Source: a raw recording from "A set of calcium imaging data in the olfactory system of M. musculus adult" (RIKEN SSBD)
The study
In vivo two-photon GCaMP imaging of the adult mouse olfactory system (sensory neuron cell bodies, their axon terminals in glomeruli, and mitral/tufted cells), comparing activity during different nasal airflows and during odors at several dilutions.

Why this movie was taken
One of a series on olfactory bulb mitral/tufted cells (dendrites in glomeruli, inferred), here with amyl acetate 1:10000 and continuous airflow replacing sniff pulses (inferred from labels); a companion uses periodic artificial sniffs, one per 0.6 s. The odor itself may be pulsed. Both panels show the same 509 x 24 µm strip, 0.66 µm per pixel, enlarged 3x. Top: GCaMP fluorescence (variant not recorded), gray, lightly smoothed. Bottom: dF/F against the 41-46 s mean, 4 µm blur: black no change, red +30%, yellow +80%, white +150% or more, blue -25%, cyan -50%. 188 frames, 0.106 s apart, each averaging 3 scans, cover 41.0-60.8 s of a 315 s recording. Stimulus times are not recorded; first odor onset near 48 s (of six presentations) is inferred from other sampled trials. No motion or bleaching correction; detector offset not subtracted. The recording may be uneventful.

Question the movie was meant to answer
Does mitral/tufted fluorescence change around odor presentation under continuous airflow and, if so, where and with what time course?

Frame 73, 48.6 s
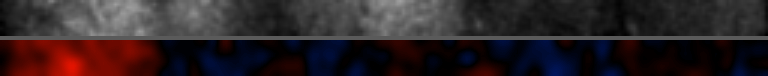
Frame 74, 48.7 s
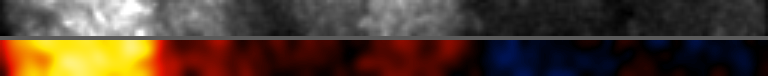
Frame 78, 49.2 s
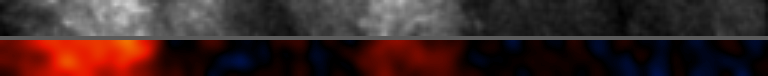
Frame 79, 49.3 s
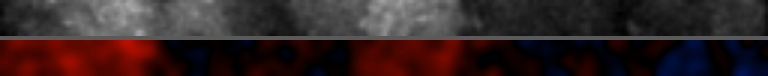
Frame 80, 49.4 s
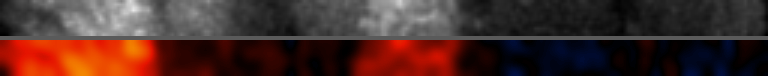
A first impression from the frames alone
Two near-replicate bursts about 0.7 s apart under nominally steady airflow. The outer lobe's tufts rise from about +15% (48.6 s) to above +150% in much of the lobe (48.8 s). They decay to about +14% (49.3 s), rise again to about +120% (49.5 s) and are at baseline by 50.0 s. Both bursts go from weak to steep within two or three frames and collapse across the whole territory at once. Steady flow was meant to remove pulsed input, so packeting the response into two bursts needs another timer. Candidates are a glomerular burst-and-terminate circuit (external tufted amplification, then periglomerular inhibition or afterhyperpolarization), residual or central breathing rhythm, or pulsed odor delivery. Two bursts do not establish a rhythm.

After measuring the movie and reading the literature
Two odor bursts under supposedly steady airflow
In one odor presentation to one mouse, under air labelled as steady, a cluster of nerve endings in the smell center lit up twice about 0.64 seconds apart and a neighbouring cluster did so weakly in step; whether the brain or the odor delivery set that timing cannot be told from these files.

What cannot be tested comes first: no odor, valve or breathing record exists for this movie, the sensory terminals were not imaged here, and only the first of six presentations is in the file. The cause is therefore open.

What is seen is solid. A territory of mitral/tufted dendrites about 96 µm wide, probably one glomerulus, rose from +15% to at least +137% in two frames, fell to +14%, rose to +118% and was at baseline by 50.0 s. The peaks, 48.85 and 49.50 s, are 0.64-0.65 s apart. Ten sub-columns agree within 0.03 s, and the bursts share time course (0.98) and spatial pattern (0.95). Motion, clipping, repeated frames and three-scan averaging do not explain them.

How widespread? Two of six regions show a clear doublet, and the second, adjacent B, is weak and partly explicable as scattered light. C has one significant peak; D rises without a clean trough; E and F show nothing.

Was the flow steady? In the periodic companion, the two most flow-sensitive glomeruli follow the pump near 1.65 Hz with 73-84% of pre-odor variance; here, 5%. Injected test rhythms show the limit: anything below roughly 30-50% of the periodic amplitude would have been missed. So a fully running pump is excluded and a weak pulsation is not. Rat bulb field potentials likewise showed no slow rhythm under steady nasal flow, without odor (PMC3027679).

The companion's same territory also peaks twice, as two sniffs would predict, but its second peak is only 0.33-0.41 of the first, followed by a -15% undershoot; under steady flow the ratio is 0.82-0.86 with no undershoot. This is one trial against one trial.

Two accounts tie at about 0.35. One is a burst-then-inhibition cycle in the bulb, for which bursting external tufted cells are established candidates (PMC3240484). The other is pulsed odor, valve transients or weak pump pulsation, favoured by B doubling in step and by an interval within half a frame of the pump period. Respiratory drive (about 0.20) could modulate the odor response alone. E's silence is weak evidence, since odor suppressed E in the companion too. Spontaneous peaks show no preferred interval near 0.64 s (2 of 18), which gives an ongoing intrinsic rhythm no support.

The first reader was right on the pixels and right that two bursts are not a rhythm. That a full periodic pump did not time them is supported; that the timer is in the glomerulus is not. I found no report of a steady-flow doublet in what I could read, but the source paper was not readable. The other five presentations would test repeatability most cheaply.

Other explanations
1. Odor arriving in two packets, valve on/off transients, or weak residual pump pulsation too small for the fits. About 0.35, level with the circuit account. For: A and B synchronous; interval near pump period; the record says odor itself may be pulsed; detection limit 30-50% of full pulsation. Against: C has one significant peak, D no clean doublet, E none. E is weak evidence because its oscillation was suppressed during odor in the periodic movie too.
2. Residual breathing moving nasal air, or central respiratory drive. About 0.20. For: D and E fluctuate irregularly, with sub-1-Hz best fits. Against: no shared rhythm (pre-odor D-E correlation 0.21, B-D 0.00). A modulation that multiplies only the odor response is not excluded, since A is silent without odor.
3. Separate ON and OFF responses, or two sensory populations with different latency. About 0.07. Against: same spatial pattern in both bursts (0.95).
4. Airflow mislabelled, pump fully on. Below 0.02: a full-strength rhythm would be seen.
5. Imaging artefact (motion, clipping, repeated frames, gain). Below 0.02.
B's doublet as scattered light from A: partly possible. B is 0.166 +/- 0.018 of A in burst 1 and 0.102 +/- 0.022 in burst 2 (white-noise errors, optimistic), about 2 SE apart, so bleed-through may account for much of it, which would leave A alone.

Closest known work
NEAREST OPENED: PMC3027679 (passages read): double-cannulated rats under urethane; continuous deodorized nasal flow at 200-800 ml/min never induced a slow rhythm in the field potential (27 trials, 3 rats). Same: no flow-locked rhythm under steady flow outside odor. Differs: no odor during continuous flow. Left as new: only a two-burst odor response in one glomerulus under nominally steady flow, in one presentation.
PMC13330860 (passages read): in humans a single sniff elicits and aligns bulb theta oscillations said to organize odor responses. Same idea, internal pacing; differs: human field potentials, a real sniff.
PMC3240484 (read): model with external tufted cells capable of endogenous bursting; mitral output still strongly shaped by input. Same candidate circuit; differs: model only.
PMC6597857 (passages read): GCaMP responses to a 150-ms artificial inhalation every 4 s; no repeated burst under steady flow in the passages read.
PMC8059884 (passages read): glutamate drive to mitral/tufted cells; locking to 2-Hz inhalation falls as concentration rises. Differs: periodic inhalation.
PMC7378796 (passages read): sniff-locking; GCaMP6f decay about 150 ms, fast enough for such bursts if a similar indicator was used.
PMC8127944 (not opened, abstract opening): responses to fluctuating plumes, relevant to rival 1.

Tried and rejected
Rejected: repeated frames, motion, clipping; pump at full strength; a wave across the lobe at this resolution (sub-columns peak within 0.03 s); an ongoing 1.55-Hz rhythm in A outside odor above 0.02 dF/F. Not rejected: flow pulsation below 30-50% of full strength, partial light bleed-through into B, odor-only respiratory modulation. A preferred 0.53-0.75-s interval among spontaneous peaks was sought and not found (2 of 18 intervals). Ten searches used; an eleventh was refused.

